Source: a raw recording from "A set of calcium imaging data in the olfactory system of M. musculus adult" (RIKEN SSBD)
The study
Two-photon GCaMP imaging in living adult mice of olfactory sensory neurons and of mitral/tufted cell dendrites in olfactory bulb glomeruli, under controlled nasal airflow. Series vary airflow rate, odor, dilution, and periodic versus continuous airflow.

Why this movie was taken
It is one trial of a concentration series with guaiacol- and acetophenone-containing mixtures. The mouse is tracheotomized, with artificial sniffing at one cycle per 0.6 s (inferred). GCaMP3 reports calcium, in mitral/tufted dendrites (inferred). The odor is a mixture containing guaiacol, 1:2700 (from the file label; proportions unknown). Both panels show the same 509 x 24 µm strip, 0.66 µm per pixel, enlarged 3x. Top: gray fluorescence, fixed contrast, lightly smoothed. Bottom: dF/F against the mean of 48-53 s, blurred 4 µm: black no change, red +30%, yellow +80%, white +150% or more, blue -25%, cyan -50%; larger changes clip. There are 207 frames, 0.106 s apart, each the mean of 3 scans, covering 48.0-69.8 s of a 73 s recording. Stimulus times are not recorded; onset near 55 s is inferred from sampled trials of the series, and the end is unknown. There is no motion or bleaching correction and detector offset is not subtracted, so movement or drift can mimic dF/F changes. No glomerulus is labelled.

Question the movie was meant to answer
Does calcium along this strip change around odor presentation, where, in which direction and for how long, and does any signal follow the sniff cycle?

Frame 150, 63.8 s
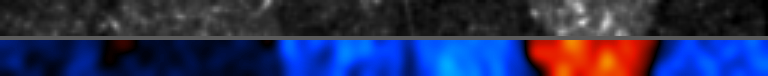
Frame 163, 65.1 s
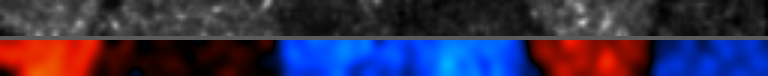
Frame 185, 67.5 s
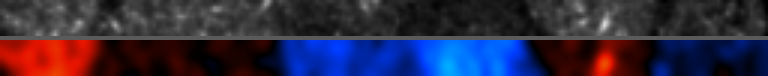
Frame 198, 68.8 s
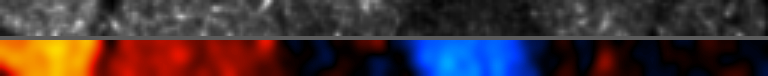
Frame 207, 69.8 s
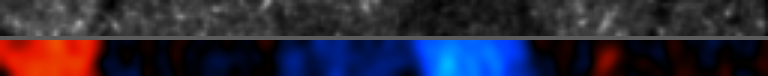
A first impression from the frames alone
Suppressed first responders return with sniff-paced peaks that keep growing, far above their pre-odor swings. Frames: after a peak near 125% and 15-20% suppression from 59.2 s, sniff-paced rises restart at about 62.9-63.4 s and grow to about 30% at 64.6 s, 50% at 67.0 s and 67% at 69.4 s, against pre-odor swings of about 12% at most. Troughs also stay raised. The growth starts about 2 s after the likely odor offset and has not ended when the movie stops. Inference: post-inhibitory facilitation, recovery of strongly adapted axons while odor desorbs from the mucosa, or raised airflow sensitivity. A washout tail alone should shrink, unless the receptors were blocked or saturated at high odor and recover as it falls.

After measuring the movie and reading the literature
Glomerulus silenced by odor returns with doubled pulses
In one trial, a spot in the mouse smell centre that answered an odor and then fell silent came back about two seconds after the odor apparently ended, pulsing with each artificial sniff about twice as strongly as before the odor.

First, what cannot be settled. The cause of this rebound is untested: there is no blank-air trial, odor record, receptor-neuron imaging or footage past 69.8 s, and all three movies come from one mouse.

What is seen is solid. Before odor most glomeruli pulse with each 0.6 s artificial sniff. The left-end glomerulus (G1) jumps to 123% dF/F, then sinks to about -20% and stops pulsing (2% of its resting amplitude), although G3 and G5 still follow every sniff. From about 63 s it returns: peaks of 29% at 64.6 s, 48% at 67.0 s and 66% at 69.4 s, with swings 2.25 times rest and troughs above the old peaks by the end. Six of six sub-regions agree.

Could the display or processing have made it? Each frame averages three scans and dF/F is blurred and referenced to a fixed baseline; these can dull peaks but not create opposite courses in neighboring glomeruli. Sine fits handle the coarse sampling of each sniff. Registration, spatial pattern and clipping argue against drift and saturation. The uncorrected detector offset shrinks dF/F in the color panel; the gray panel shows the same course.

Does it generalize? Partly. G1 overshoots in 3 of 3 trials, but it keeps growing to the end in only 1 of 3; with the acetophenone mixture it peaks near 65 s and declines. In those two trials G1 was not silenced below rest and began from a depressed, weakly pulsing baseline, which inflates dF/F. Counting the full sequence, excitation then silence, gives 7 of 18 glomerulus-trials, of which 3 overshoot (G1 here; G6 in both acetophenone trials). G4 never recovers in 3 of 3, and G6 here only regains rest.

I lean, weakly (40%), to adaptation or spike block easing while residual odor clears: the rise-then-fall shape fits, and spike inactivation at high odor is proposed in print. A raised gain of the airflow response is nearly as likely (35%): the three overshooting, previously silenced cases return within 27 ms of resting phase. Against that, G4 fails, G3 does not overshoot, scaling is only roughly proportional, and main G6 and G3 return early. Phase does not decide in G1, since it had already moved near rest during odor in the acetophenone trials. A history-dependent baseline is a third option (20%). Restart time did not change with dilution, which does not help the unblocking idea.

The source paper could not be read. The nearest paper opened, PMC3578271, reports rebound firing after odor inhibition in 4 of 7 juxtaglomerular neurons. What remains new is the delayed, sniff-locked, doubled return of a mitral/tufted glomerular signal after excitation and silence: a new case of a known kind.

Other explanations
1. Raised gain of the airflow-driven signal, in the nose or by post-inhibitory facilitation in the bulb (about 35%). For: in the 3 silenced-then-overshooting cases the amplitude is x1.8-2.25 and the late phase is within 27 ms of rest; G2 also ends with amplitude x1.3-1.4. Against: G4 0 of 3; G3, suppressed after odor, stays at amplitude x0.8-0.93; scaling is not purely proportional (amplitude over above-floor mean falls from 0.30-0.37 at rest to 0.26 in main G1, and from about 0.5 to 0.25 in the acetophenone trials); main G6 returns 89 then 42 ms early, and main G3 56 then 34 ms early, so resting phase is not universal. In G1 the phase test is not decisive, because by 59.2 s it was already within about 30 ms of rest during odor in the acetophenone trials.
2. History-dependent resting level (about 20%, raised). For: in the acetophenone trials G1 rested near its floor (0.40 of G2 against 0.73 in the main movie) with a weak rhythm, and the rebound peak was 1.9-2.0 times resting G2 in all three, so much of the large dF/F there may be return from a depressed baseline. Against: main G1 exceeds a normally pulsing rest state, and the acetophenone rebounds decline again. Detector offset and per-movie display contrast limit this comparison.
3. Odor still on or a second pulse (about 3%). G3 stops abruptly and goes dark at 61.3 s in the same strip.
4. Drift, focus, bleaching or display artefact (about 2%). Contradicted by checks.

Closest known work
PMC3578271 (opened, passages), the nearest: mouse juxtaglomerular neurons inhibited by odor resumed firing rapidly after it ended, 4 of 7 above the prestimulus rate; separate OFF cells. Same: activity above baseline after odor-evoked suppression. Left as new: mitral/tufted glomerular signal, excitation then silence, about 2 s delay, and a return locked to each sniff with about doubled swings.
PMC6397952 (opened, passages): mitral/tufted cells signalling concentration decrements on the single-sniff scale. Differs: immediate, not delayed and growing.
PMC6045664 (opened, passages): receptor-neuron output limited at high odor, Na+ channel inactivation proposed. Bears on mechanism only; no post-odor return in the passages read.
PMC11908152 (opened, passages): mitral/tufted glomeruli with smaller responses at higher concentration; no match for 'offset' or 'undershoot'.
PMC7335155 (opened, passages): receptor-neuron mixture antagonism; no rebound passage returned.
PMC5719977 and PMC8369031 (keyword checks only): no match for offset or rebound.
PMC3098702, Ghatpande and Reisert 2011: not available, a lead only.

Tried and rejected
Corrected from my first draft: (a) that G1 lost its rhythm and fell below rest in general: true in 1 of 3 trials; (b) that overshoot marks glomeruli that collapsed: 3 of 7; (c) that swing and mean scale in proportion: only roughly; (d) that the rebound keeps resting phase everywhere: main G6 and G3 return early.
Also rejected: drift or focus; clipping as the source of growth in the main movie; reading absolute dF/F from the gray panel, whose subtracted black level exaggerates it (about 160% against 66%); a dilution effect on restart time (62.6 s in both). Opening another trial was refused.

